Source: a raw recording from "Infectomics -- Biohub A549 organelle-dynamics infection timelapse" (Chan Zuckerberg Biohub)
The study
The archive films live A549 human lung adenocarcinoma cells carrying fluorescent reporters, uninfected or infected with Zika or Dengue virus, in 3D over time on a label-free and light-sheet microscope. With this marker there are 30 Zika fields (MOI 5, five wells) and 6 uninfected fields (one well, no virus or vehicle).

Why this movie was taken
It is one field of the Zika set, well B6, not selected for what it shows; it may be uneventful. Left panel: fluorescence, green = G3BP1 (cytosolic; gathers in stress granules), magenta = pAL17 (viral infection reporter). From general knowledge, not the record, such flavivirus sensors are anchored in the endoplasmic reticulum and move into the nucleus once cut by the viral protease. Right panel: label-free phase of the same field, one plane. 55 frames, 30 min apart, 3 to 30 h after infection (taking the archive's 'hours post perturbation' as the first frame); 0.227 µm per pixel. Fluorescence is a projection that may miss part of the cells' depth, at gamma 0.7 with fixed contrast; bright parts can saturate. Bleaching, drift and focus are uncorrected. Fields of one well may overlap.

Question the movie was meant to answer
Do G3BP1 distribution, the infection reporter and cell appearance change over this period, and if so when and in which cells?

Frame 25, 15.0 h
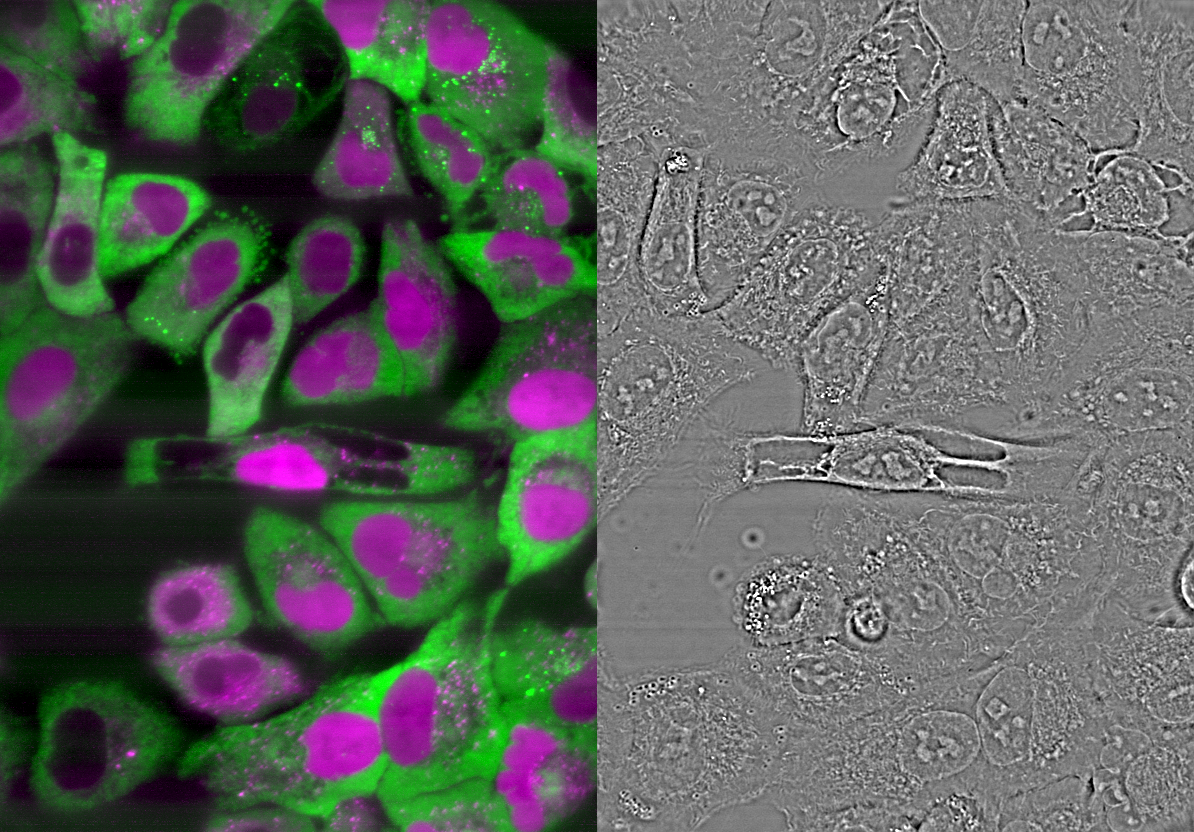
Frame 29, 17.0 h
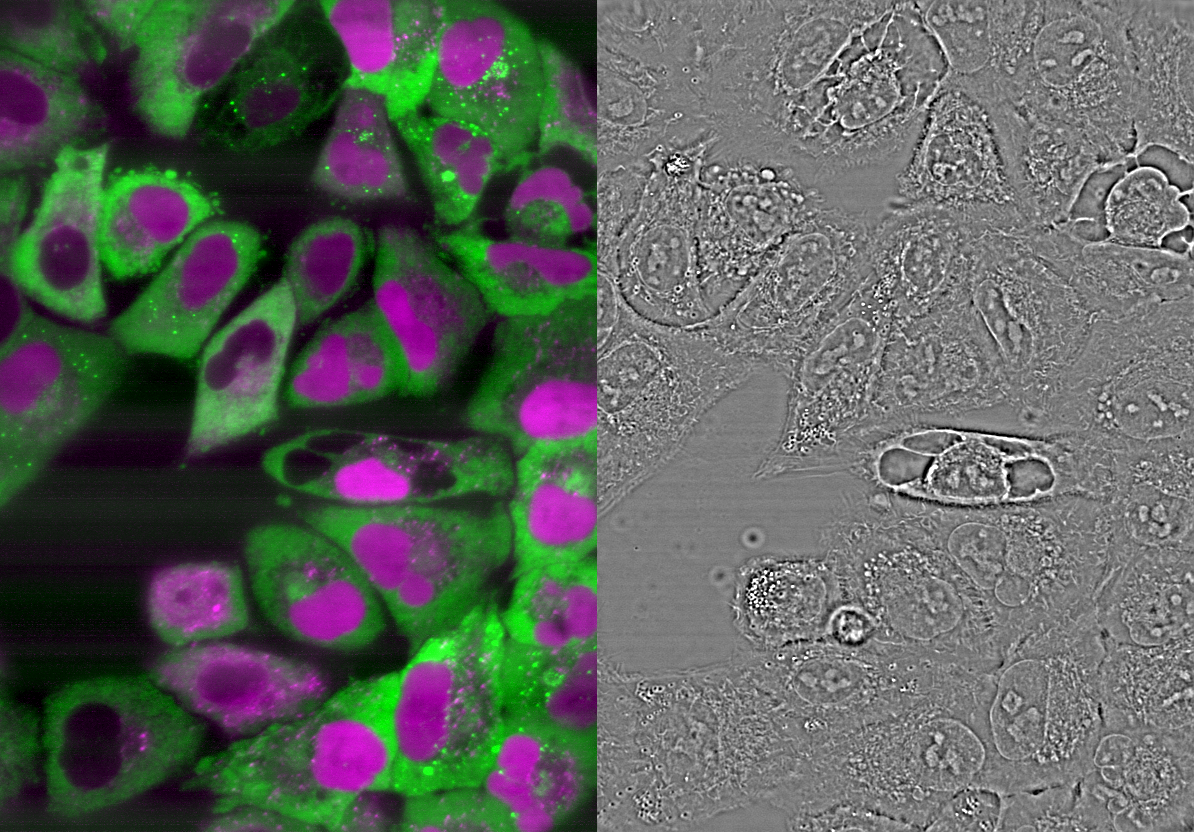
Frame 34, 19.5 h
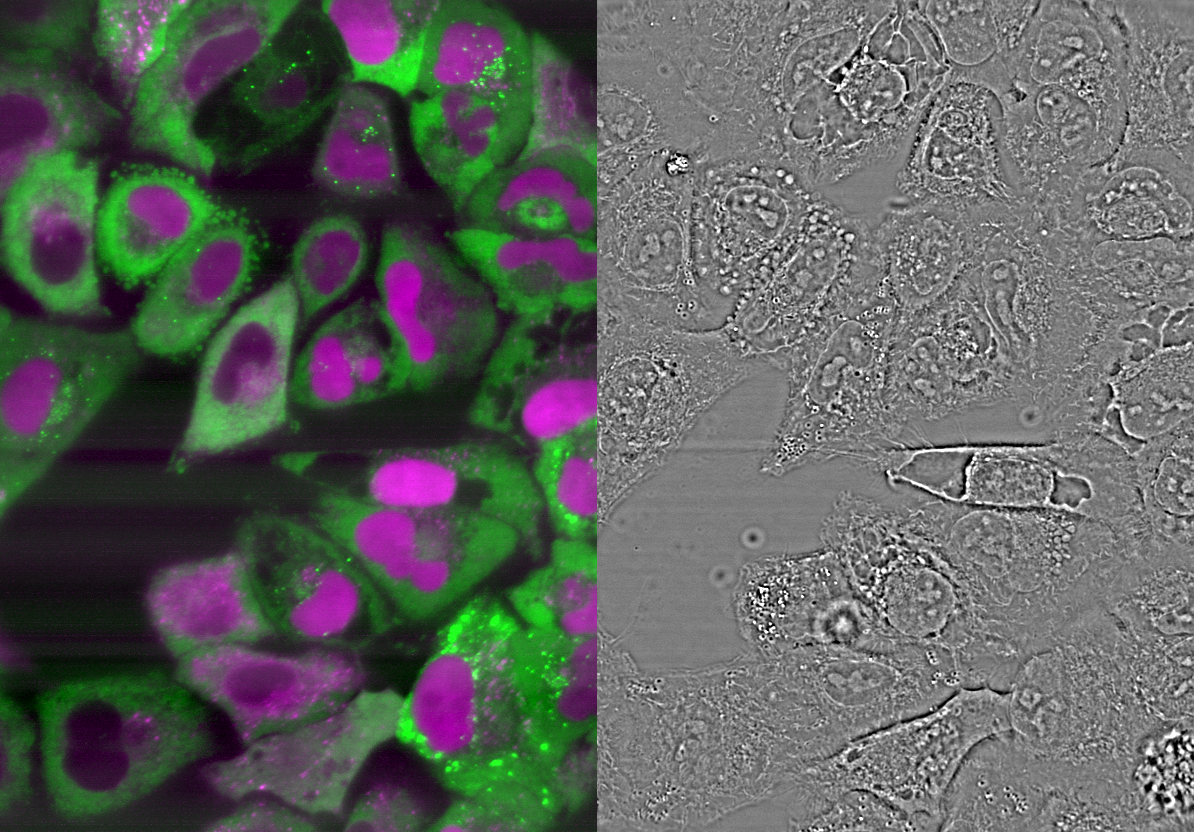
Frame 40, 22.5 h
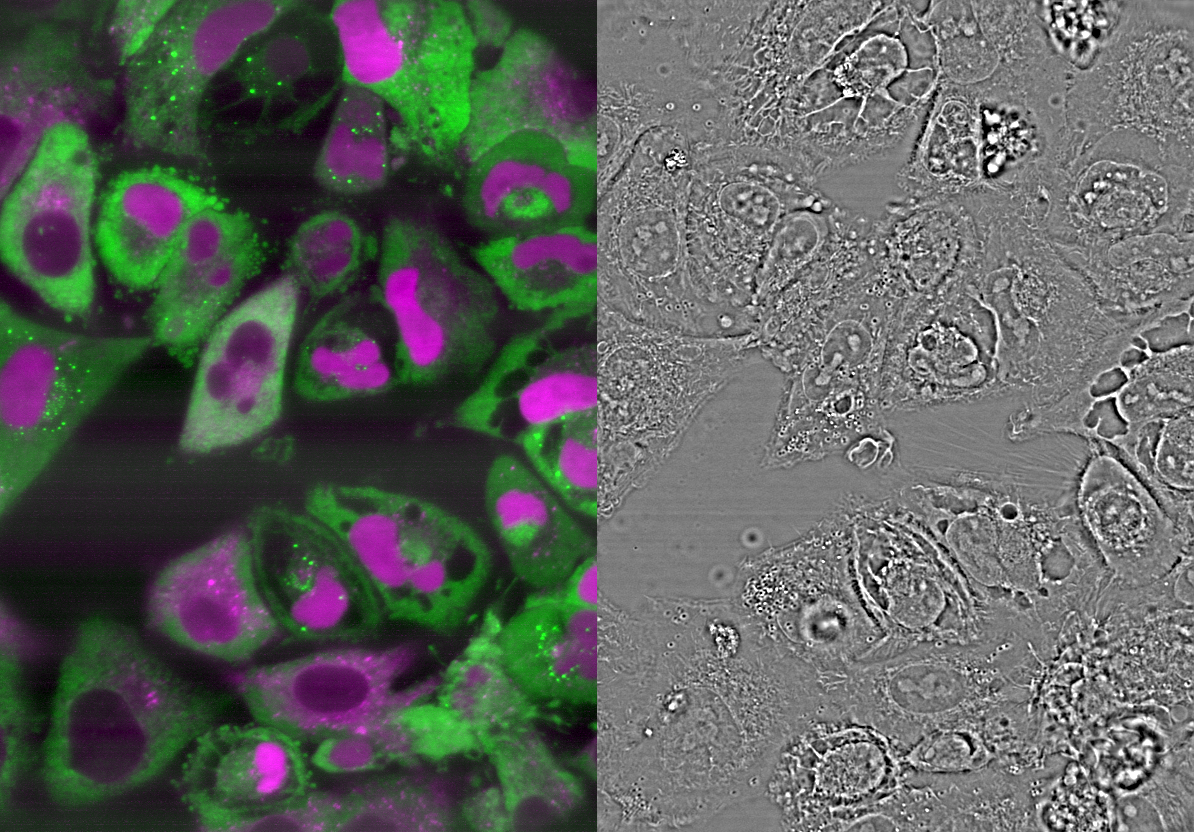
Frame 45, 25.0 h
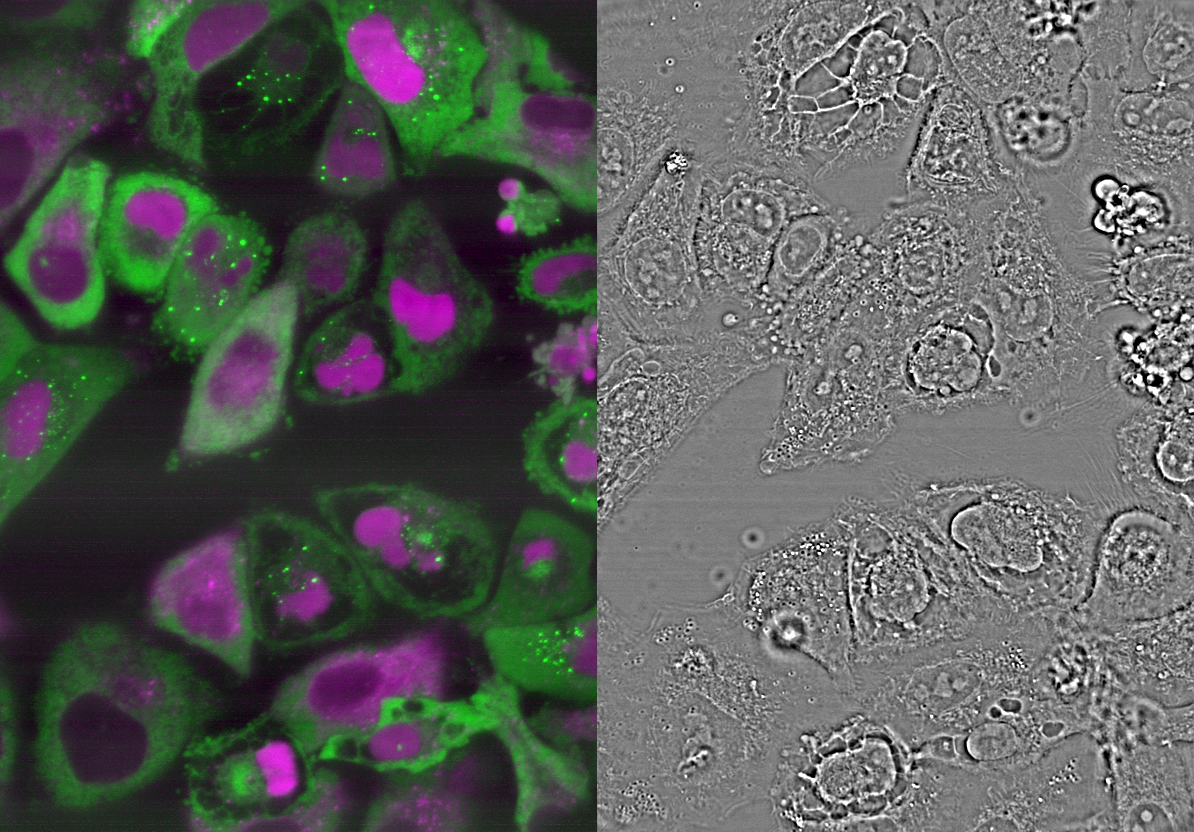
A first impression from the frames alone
Two neighbours repeat the same sequence: juxtanuclear G3BP1 patch, then vacuoles, then discrete foci, about 4.5 h apart. Seen: the oval left cell has a soft G3BP1 patch beside its nucleus at 16.0-17.5 h, opens vacuoles at 18.0 h, and holds discrete foci over dimmed cytosol by 18.5-19.0 h. The right cell shows a patch in its nuclear notch at 20.5-22.0 h, vacuoles at 22.5 h and foci by 23.0 h. The order and the short vacuole-to-foci interval repeat. Elsewhere an upper-right cell's juxtanuclear clump also breaks into scattered foci by 14.5 h as the cell beneath it vacuolates. Inference: the late foci may be fragments of a G3BP1-rich viral compartment, or condensates set off by cytosol being crowded or ionically altered as fluid moves into vacuoles, rather than classical translation-arrest granules. Stress granules arising at the same time remain possible.

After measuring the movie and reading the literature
Infected cells' G3BP1 patch, vacuoles, then sudden granules
In seven hand-picked cells from three Zika-infected wells, a soft cloud of the stress-granule protein G3BP1 beside the nucleus was followed by large vacuoles and then, within about 0.5 to 2.5 hours, by small G3BP1 granules, but other cells broke this order and the cause was not tested.

What was not tested comes first: no marker identifies the patch or the granules, no treatment separates vacuoles from foci, and no unselected lag test was run. Cause is therefore inference.

The described sequence is real in both named cells. On the left, a G3BP1 patch is distinct by frame 27, vacuoles open at frame 31 (18.0 h), and sharp foci go from 1 to 20 at frame 32. On the right, vacuoles open at 39-40 and foci go from 6 to 23 at frame 41. A third cell, top right, repeats it, as do two neighbours in well B5 and two cells in D5. That makes 7 of 9 vacuolating cells whose order I resolved, all picked by eye, with a measured foci step in 4 of the 7. One uninfected field, viewed at six frames, showed none of it.

Two of the nine break the order. The tapering cell carried vacuoles for 8 h without foci, and a D5 cell had foci before large vacuoles. At least six further cells formed foci with no preceding vacuoles, including the reader's own 'upper-right' cell and one whose reporter was still mostly outside the nucleus. Vacuoles are neither necessary nor sufficient for foci. Cytosolic dimming started before the foci and partly follows field-wide fading.

The first foci are unlikely to be pieces of the patch. On the left none of 20 lay within 4 µm and the patch was at its brightest; on the right 2 of 23 did. Half an hour later the left patch halves and puncta take its place. Projection cannot create that lateral separation, but travel within 30 min is not excluded and random placement was not modelled.

The best reading, about even odds, is ordinary G3BP1 granules arising in the late crisis that also vacuolates some cells. Published work puts G3BP1 at ZIKV replication complexes, and reports granules in about 10% of ZIKV-infected A549 cells, RNase L bodies in wild-type A549 cells given dsRNA, and condensation that correlates with disrupted replication organelles. The movie cannot tell these granule types apart.

The nearest opened paper is PMC10830107. What remains new is small: the live order in seven cells and the far-first, patch-later geometry in two. The archive has no paper, and the search was confined to open titles and abstracts. An unbiased alignment over all 30 fields, with the stains above and RNase L- and PKR-knockout cells, would decide it.

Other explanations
1. First foci are patch fragments: about 15%. Against: distances above, and left patch undiminished at that frame. Not excluded: granules could travel in the unsampled 30 min, and the right patch could not be measured at that frame. The later juxtanuclear puncta probably do form from or in the patch (about 60%).
2. Vacuoles trigger the foci by crowding or ionic change: about 20%. For: 7 of 9 cells. Against as the sole cause: one cell vacuolated 8 h without foci, one had foci first, at least 6 had foci with no preceding vacuoles.
3. Chance order of two common late events in cells picked by eye: about 15%; no shuffled-lag test was run.
4. Imaging artefact: under 5%. Lateral distance is a lower limit on true distance, so projection cannot create the foci-to-patch separation, but foci entering the projected depth could sharpen their onset, and 30-min sampling limits the lag. Phase and fluorescence agree on vacuoles and adjacent cells do not change at the same frame. Averaging does not enter: the claims are single-cell.

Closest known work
Nearest: PMC10830107 (passages opened): G3BP1 condenses WNV, ZIKV and SARS-CoV-2 RNA, correlating with disrupted replication organelles; wild-type A549 cells make RNase L bodies in response to dsRNA, RNase L-KO cells make stress granules; 10% of ZIKV-infected A549 cells had stress granules at 24 h. Same: G3BP1 foci, A549, ZIKV. Differs: passages read use fixed-cell stains, with no vacuole timing.
PMC6613768 (passages opened): ZIKV relocalises G3BP1 to replication complexes (dsRNA, NS5); about 10% of infected Huh7 cells have foci at 24 h. Differs: fixed cells, no vacuole link.
PMC5225315 (passages opened): DENV and ZIKV suppress stress granules. Differs: no vacuole sequence in the passages read.
PMC5531678 (abstract only): ZIKV inhibits stress granule assembly. PMC9555206 (abstract only): ZIKV-induced vacuoles as a sign of paraptosis; no G3BP1. PMC9640912 (abstract only): live DENV ER reporter.
Monel et al. 2017 on ZIKV vacuolation is recalled, not found by search.
Left as new: only the live single-cell order in 7 cells and the far-first, patch-later geometry in 2.

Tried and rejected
First foci counter counted cytosolic texture (45-90 before onset) and was discarded. The stricter counter works in sparse, dim cells but shows no clean step in both B5 cells and the D5 low-left cell. Phase texture is not specific to vacuoles: it also rose (31 to 40) in the non-vacuolated B6 foci cell at frames 16-19, so vacuoles were confirmed by eye. In the top-right lower cell it fell back to 22-25 by frames 33-34, so vacuolation there may have receded, or the track may have slipped. Field-wide spot density was already higher in the infected fields at frame 1 (5.3-7.0 vs 3.9 per 1000 µm²) and was not monotonic: main 7.0, 19.3, 10.7 at frames 1, 43, 55; B5 7.0, 8.3, 5.2; control 3.9, 1.0, 1.9. It is weak support. The tapering cell could not be tracked. One run gave no output. No shuffled-lag or random-position test was done.

